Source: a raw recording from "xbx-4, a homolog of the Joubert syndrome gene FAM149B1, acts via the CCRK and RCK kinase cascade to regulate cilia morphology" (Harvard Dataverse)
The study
The authors filmed GFP-tagged XBX-4 in sensory cilia of live C. elegans, in amphid (head), phasmid (tail) and AWA olfactory neurons, in wild type and in mutants of dyf-18, which encodes the worm CCRK kinase. The collection was made for kymographs and particle velocity measurements, and includes recordings filed as not moving or discarded.

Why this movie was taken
It is one of several wild-type phasmid recordings. It shows the tail of a live worm; grey is XBX-4::GFP, expressed from the xbx-4 promoter (promoter and tag order inferred from the file name). Dendrites and tissue autofluorescence may also be visible. Single plane, one channel (488 nm), 267 frames 0.301 s apart, 0 to 80.0 s; 512 x 512 px at 0.133 µm per pixel (about 68 µm across). No stimulus is recorded; age, immobilisation and orientation are unknown. Fixed contrast with gamma 0.54, light smoothing, no bleach correction; the brightest spots may clip. The stack was probably motion-aligned before deposit, so shifting black edges and whole-image jumps or rotations can be artefacts.

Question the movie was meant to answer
How is XBX-4::GFP distributed in wild-type phasmid cilia, and does any of it move along them, and if so in which direction and how fast?

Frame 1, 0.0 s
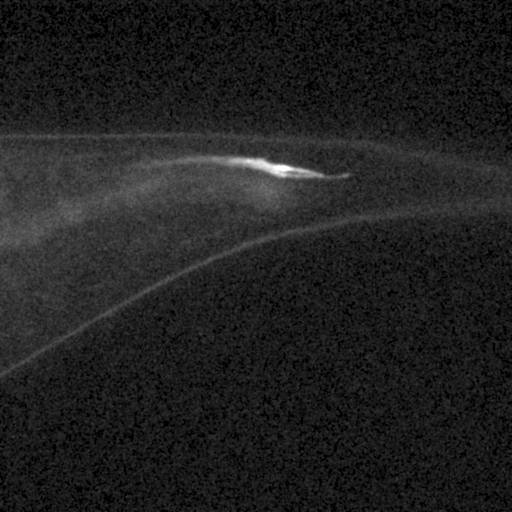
The phasmids are paired chemosensory organs in the worm's tail. On each side, the PHA and PHB neurons send dendrites back from cell bodies in the lumbar ganglion, and each dendrite ends in a cilium about 8 µm long, held in a channel made by sheath and socket glia. In other work, intraflagellar transport (IFT) builds these cilia: kinesin-II and OSM-3 carry trains outward at about 0.7 µm/s through the doublet-microtubule middle segment, OSM-3 alone runs at about 1.2 µm/s in the singlet distal segment, and dynein-2 returns them. DYF-18/CCRK belongs to a kinase pathway that tunes cilium length and IFT. The recording asks whether XBX-4 rides these trains or mainly resides in the cilium.

Here XBX-4::GFP is strongly enriched at the ciliary end of the neurons. It fills the last stretch of dendrite more weakly, peaks probably around the ciliary bases, and continues into two closely apposed strands, probably the PHA and PHB cilia. These converge into a thinner, dimmer process, perhaps distal segments, ending roughly 9 µm beyond the peak. The blurred patch nearby may be the opposite phasmid, out of focus; the diffuse anterior haze is probably autofluorescence. A single frame cannot separate moving from resident protein.

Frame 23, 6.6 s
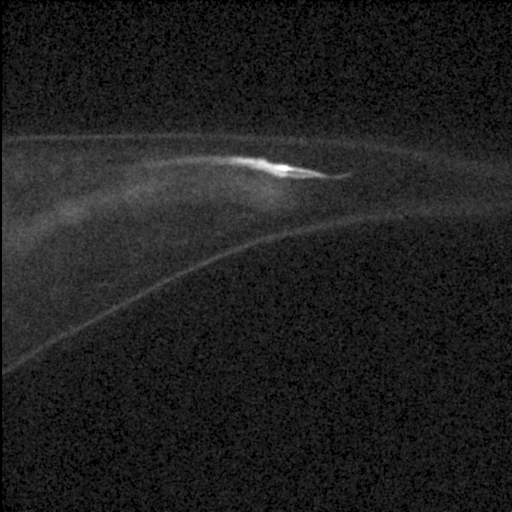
The phasmid cilia hold a steady distribution of XBX-4::GFP over these 6.6 s. The protein stays concentrated around the probable ciliary bases, extends into both strands and thins toward the same distal end, with no sign of the cilia emptying, filling or changing length. The peak stays put, so much of the bright pool is either retained there or replaced as fast as it leaves.

That steadiness does not exclude transport. At the IFT speeds known from other work, a train could cover about 5 to 8 µm in this time, most of a cilium, and balanced outward and return traffic would leave the average profile unchanged. The distal process looks slightly more even than at the start, where a faint spot lay near its tip, but that difference is within noise or focus variation, and I cannot follow any particle from base to tip. The small shift of the body wall relative to the cilia is probably slight worm movement or alignment, not XBX-4 motion.

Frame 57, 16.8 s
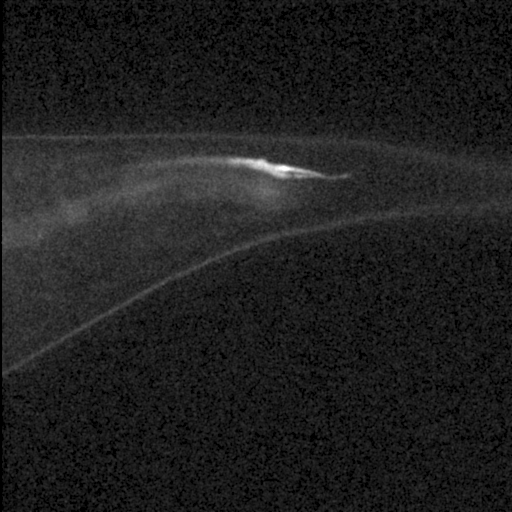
The phasmid cilia keep the same overall XBX-4::GFP distribution, but a small part of the protein now appears to move. From about 14.8 s a faint bright stretch leaves the base of the dimmer strand and shifts outward at roughly 0.5 µm/s, covering about 1 µm by 16.8 s. In other work IFT in phasmid cilia runs at about 0.5 µm/s just beyond the transition zone (PMC9300729), so this is a candidate train, though only a few percent above the resident signal.

The dendrite, bases and strands dim together by several percent, while the distal process and neighbouring patch hold steady. Bleaching alone should not spare those parts, so slow focus drift probably contributes; export is less likely because nothing farther along gains as much. A faint spot is again visible near the distal tip, but nothing can be followed into it.

The tail also twitches twice, near 6.9 and 12.0 s: the anterior body walls draw inward, a spot in the haze sharpens, and all of it reverses within about a second, as expected of brief muscle contractions.

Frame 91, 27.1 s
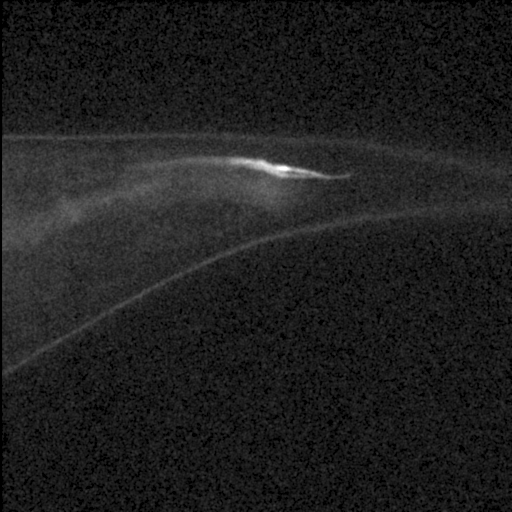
The phasmid cilia hold their XBX-4::GFP pattern while the outward-moving stretch in the dimmer strand finishes its run. Continuing at about 0.5 µm/s, it reaches the point where the strands converge at about 22 s. It fades into the thinner distal process there, so turnaround at the tip cannot be seen. A kinesin-II-driven train in the middle segment would explain this direction and speed, but this recording does not show the motor.

The protein still peaks around the probable ciliary bases, fills both strands and reaches an unchanged distal end. The bases and the adjoining dendrite keep dimming slowly, by several percent more, while the distal process does not. The loss seen at 16.8 s is therefore a continuing drift. Focus, with some bleaching, fits it better than export does, because it affects dendrite and bases alike.

The distal process now carries XBX-4 more evenly, without the distinct spot near its tip. That argues against a large fixed tip pool, although flicker or focus could also hide one. Most protein stays resident, and return movement is not resolved.

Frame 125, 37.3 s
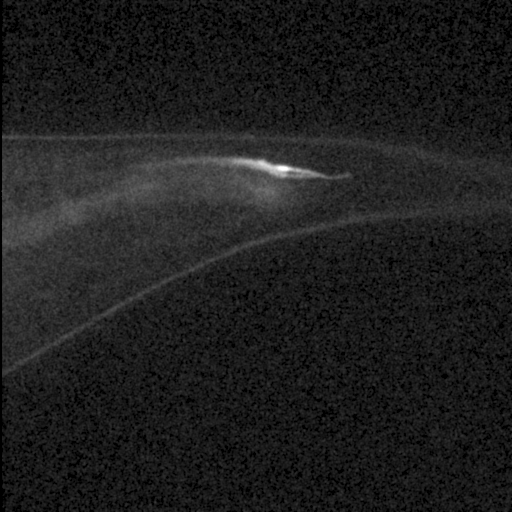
The brighter phasmid strand probably carries a pulse of XBX-4::GFP outward early in this interval. Followed from just before 27 s, it moves at about 1 µm/s and reaches the convergence of the strands at about 30 s. That is within the range of IFT in these cilia, which in other work accelerates from about 0.5 to over 1 µm/s with distance from the base (PMC9300729). From about 30 to 35 s the thin distal process then carries some 10% more signal, before falling back by 37.3 s. Cargo arriving and leaving could do this, but a slight focus change could too, and no particle can be followed into the tip.

The protein still peaks around the probable bases, fills both strands and ends at the same distal point, so cilium length looks stable. The bases and the dendrite leading to them go on dimming slowly, and the strands lose signal as well late in the interval. This loss is shared along more than 10 µm of neuron and fits focus drift plus bleaching better than transport. Return movement is not resolved.

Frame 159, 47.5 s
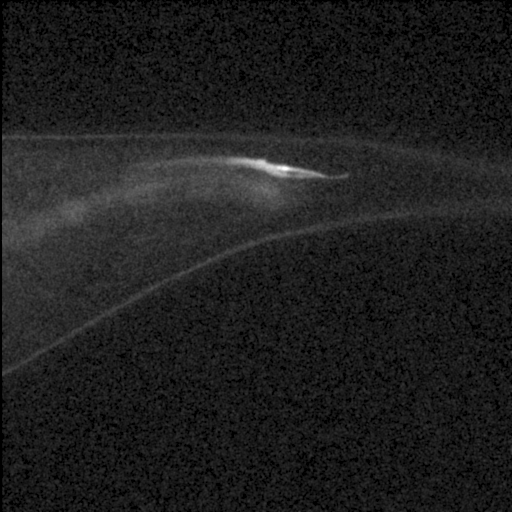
The brighter phasmid strand sends a clear pulse of XBX-4::GFP outward in this interval. It leaves the base at about 40.0 s, moves at close to 1 µm/s and reaches the convergence of the strands at about 44 s, as expected if XBX-4 rides an anterograde IFT train. It rises only slightly above the resident protein, which still peaks at the probable bases, fills both strands and reaches the same distal end.

The bases continue the slow dimming seen so far, now about a quarter below the start, with the dendrite dimming in parallel and the strands holding level. A loss shared by dendrite and base is better explained by focus drift and some bleaching than by export, although the pulse shows that some protein does move outward.

The tail twitches again between about 45.5 and 46.1 s: the anterior body walls draw inward, a spot in the haze sharpens, and both relax within a second. A short muscle contraction is likely. The distal process dims briefly around this time, so that change is probably movement through focus. Its tip enrichment remains inconsistent, and I can follow no return.

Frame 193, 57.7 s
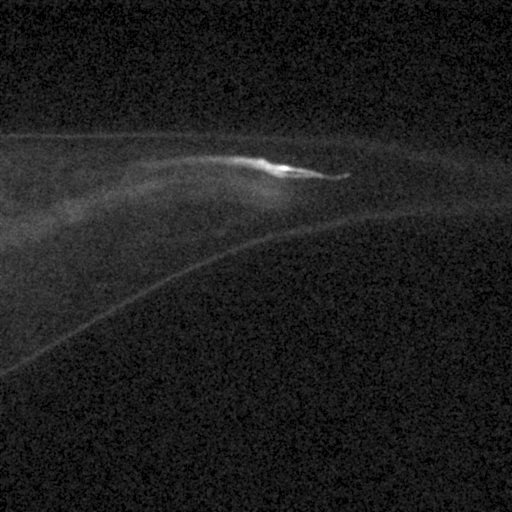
The tail shifts abruptly through focus at 56.9 s, and the phasmid neurons' apparent loss of XBX-4::GFP partly reverses. Bases and dendrite had dimmed slowly to about three quarters of their starting level by 56.6 s; both then brighten by about 16% within 0.3 s, while the thin distal process does not change. No motor could load protein along more than 10 µm of dendrite in that time, so the neuron has come nearer the focal plane. The earlier decline was therefore at least partly focus drift rather than export or bleaching alone.

Outward movement does not depend on this jump. From about 27 to 54 s, before it, faint fluctuations in the brighter strand shift from base toward tip at about 0.7 µm/s, as expected for IFT in the middle segment. Evidence for movement in the dimmer strand is weak over the same period, and return traffic is not resolved.

XBX-4 otherwise stays where it was: richest around the probable bases, present in both strands and reaching an unchanged distal end. Most of it is therefore resident or exchanged in balance.

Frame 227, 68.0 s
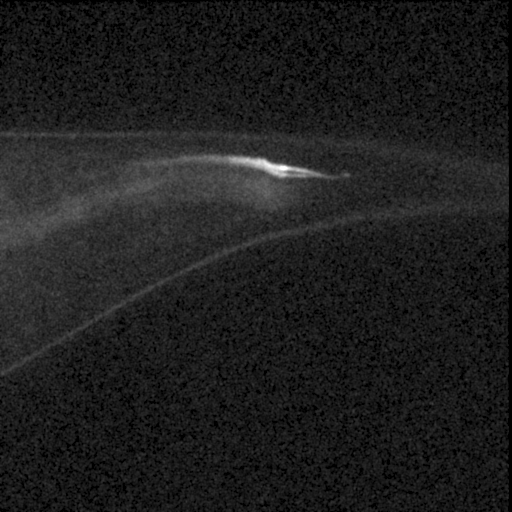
The phasmid neuron comes still closer to focus at about 58.4 s, when dendrite and bases brighten by a further tenth, again too suddenly and over too great a length for transport. The strands gain slightly over the next second. XBX-4::GFP remains richest around the probable bases and present in both strands.

The thin distal process behaves differently. From about 60 s it dims by roughly a fifth, with a brief partial recovery just past the convergence of the strands near 66 to 68 s. A faint spot remains at the same distal end, so the cilia have not visibly shortened. Protein returning toward the base, with less arriving, could thin the distal pool, but no return movement is resolved. A tilt that brings the dendrite into focus while the tip leaves it is more likely, given the jumps just seen. Bleaching alone fits poorly, because the dendrite and bases are now brighter than before the jumps.

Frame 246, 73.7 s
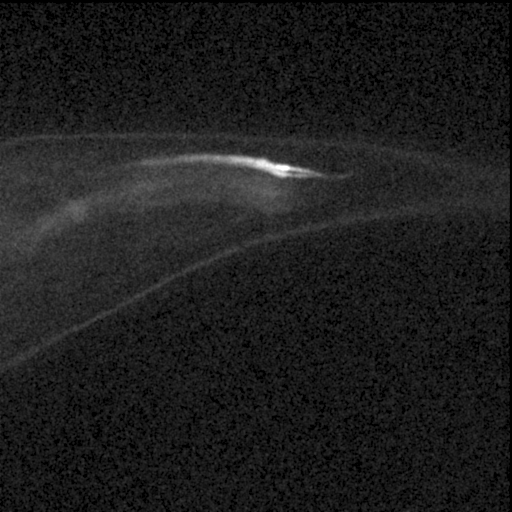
The phasmid neuron shifts through focus again at about 69 s, and the tail then contracts briefly. Between 68.6 and 69.2 s the dendrite and bases brighten together by a little over 10%, the more anterior dendrite by about a fifth, and the dendrite looks narrower. Over the next 2 s the process just beyond the convergence of the strands dims. One end sharpening while the other fades fits a lasting tilt better than XBX-4 moving from tip to dendrite, because the dendrite changes in well under a second along its length.

From about 73.1 s the anterior body walls curve inward, by about half a micrometre by 73.7 s, and the haze bends and sharpens, while the cilia shift by no more than about 0.3 µm. Rotation by the alignment step would not draw opposite walls together, so this is probably a short muscle contraction, like the earlier twitches.

XBX-4 is still richest around the probable bases and along both strands. The distal process stays weak, with a less distinct tip spot, and reaches the same end.

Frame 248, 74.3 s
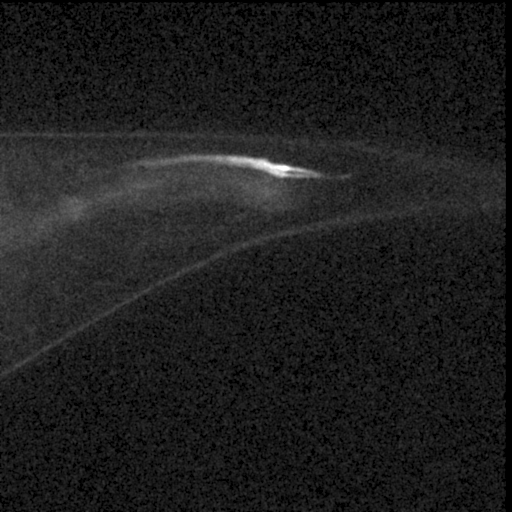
The tail relaxes from the small contraction noted at 73.7 s. Over 0.6 s the anterior body walls spread apart again, the lower one already by 74.0 s and the upper one by 74.3 s. A spot in the anterior haze is sharpest at 74.0 s and then blurs. A brief muscle contraction that then relaxes is a likely cause. This quick reversal supports a real tail movement through focus, and argues against XBX-4 having entered the haze.

The cilia keep their XBX-4::GFP pattern, with the same basal peak, two strands and weak distal process. The tip spot looks marginally clearer, which is within its usual flicker. The bases hardly move, and the distal part moves anteriorly by no more than about 0.2 µm, probably from tail motion plus alignment. An IFT train would travel about 0.4 to 0.7 µm in this time, so the shift is too small to pass for a full train step, but it could blur a short track. No XBX-4 is seen moving relative to its cilium in this brief interval.

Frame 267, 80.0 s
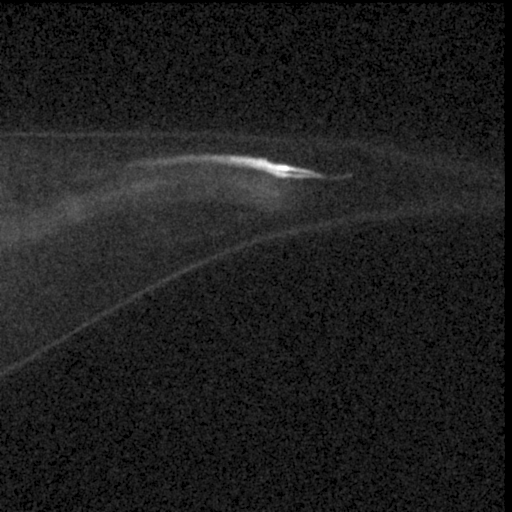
The phasmid cilia end the recording with XBX-4::GFP where it has been throughout: richest around the probable bases, present in both strands and reaching the same distal end. The tail stays quiet after its contraction, and neither cilium has visibly lengthened or shortened.

The thin distal process remains faint, at little more than half its starting signal, and does not recover. The dendrite and bases stay near their starting brightness, so a lasting tilt is the simplest cause, though some loss of distal protein cannot be excluded.

Over 80 s, most XBX-4 behaves as a large resident pool, probably retained near the bases or exchanged in balance. A small part, perhaps about 5% of the strand signal, moves outward: faint fluctuations in both strands travel from base toward tip at about 0.6 to 0.7 µm/s, and this persists when the focus jumps and twitches are left out. That fits XBX-4 riding anterograde IFT trains. Return movement is not resolved, nor is a direction in the distal process.

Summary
The phasmid neurons PHA and PHB sense chemicals through cilia at the ends of their dendrites. In other work, kinesin-II and OSM-3 carry cargo outward along such cilia and dynein-2 brings it back.

From 0 to 80 s, XBX-4::GFP stays most concentrated around the probable ciliary bases. It extends into two strands, probably the PHA and PHB cilia, and more weakly into a thin distal process ending about 9 µm beyond the peak. The adjoining dendrite also carries it. Ciliary length does not visibly change. On top of this resident pool, a small part of the XBX-4 moves outward along both strands.

The dendrite and bases dim slowly by about a quarter until 56.6 s, then brighten in jumps at 56.9, 58.4 and about 69 s, back to about their starting level. Each jump is too sudden for transport, so focus, more than bleaching or export, explains both the decline and its reversal. The distal process dims after about 60 s and does not recover, probably because the tail has tilted. The tail also twitches briefly near 6.9, 12.0, 45.8 and 74 s.

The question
Distribution is clear: XBX-4::GFP is richest around the probable ciliary bases, present in the distal dendrite and both strands, and weaker distally.

Some of it moves, and outward. Along both strands, faint fluctuations travel from base toward tip at about 0.6 to 0.7 µm/s (roughly 0.5 to 0.9), including when focus jumps and twitches are left out. The dendrite, body wall and background show no comparable pattern. Individual pulses can be followed from about 14.8 s (about 0.5 µm/s), 26.2 s and 40.0 s (about 1 µm/s). Three other wild-type recordings in the collection show the same outward bias, at about 0.4 to 1.1 µm/s. These values match IFT in phasmid cilia, about 0.5 µm/s near the transition zone and rising above 1 µm/s (PMC9300729), so XBX-4 probably rides anterograde trains; no motor is labelled here.

Return movement is not resolved: hints near 0.8 to 1.2 µm/s barely exceed the controls, and a weak return flow would be missed. Beyond the convergence of the strands, no direction can be assigned. The moving part is small, perhaps 5% of the strand signal, and the rest is retained or exchanged in balance.

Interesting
1. XBX-4 signal drops where the two strands converge, about 5 to 6 µm beyond the peak, and outward movement is clear before that point but not after it. XBX-4 might favour middle segments over distal singlets. Confidence is moderate for the drop but low for its cause, since one cilium ending early, a thinner process or defocus could also produce it. Co-imaging a middle-segment tubulin or kinesin-II marker in z-stacks would test this.

2. Pulses in the strands range from about 0.5 to 1 µm/s. XBX-4 could travel with trains carrying different mixes of kinesin-II and OSM-3, or speed up as OSM-3 takes over. Confidence in the outward direction is high, but low for differences between so few pulses. Two-colour imaging with an IFT protein, and the same measurement without kinesin-II, would test this.

3. The brightest XBX-4 signal stays in place for 80 s, suggesting a basal or transition-zone reservoir that feeds the moving part. Confidence is high for persistence, but low for anchoring, because two overlapping cilia could add to the peak and its brightest points clip. A transition-zone marker would locate it, and bleaching the base and then, separately, a strand would measure exchange.

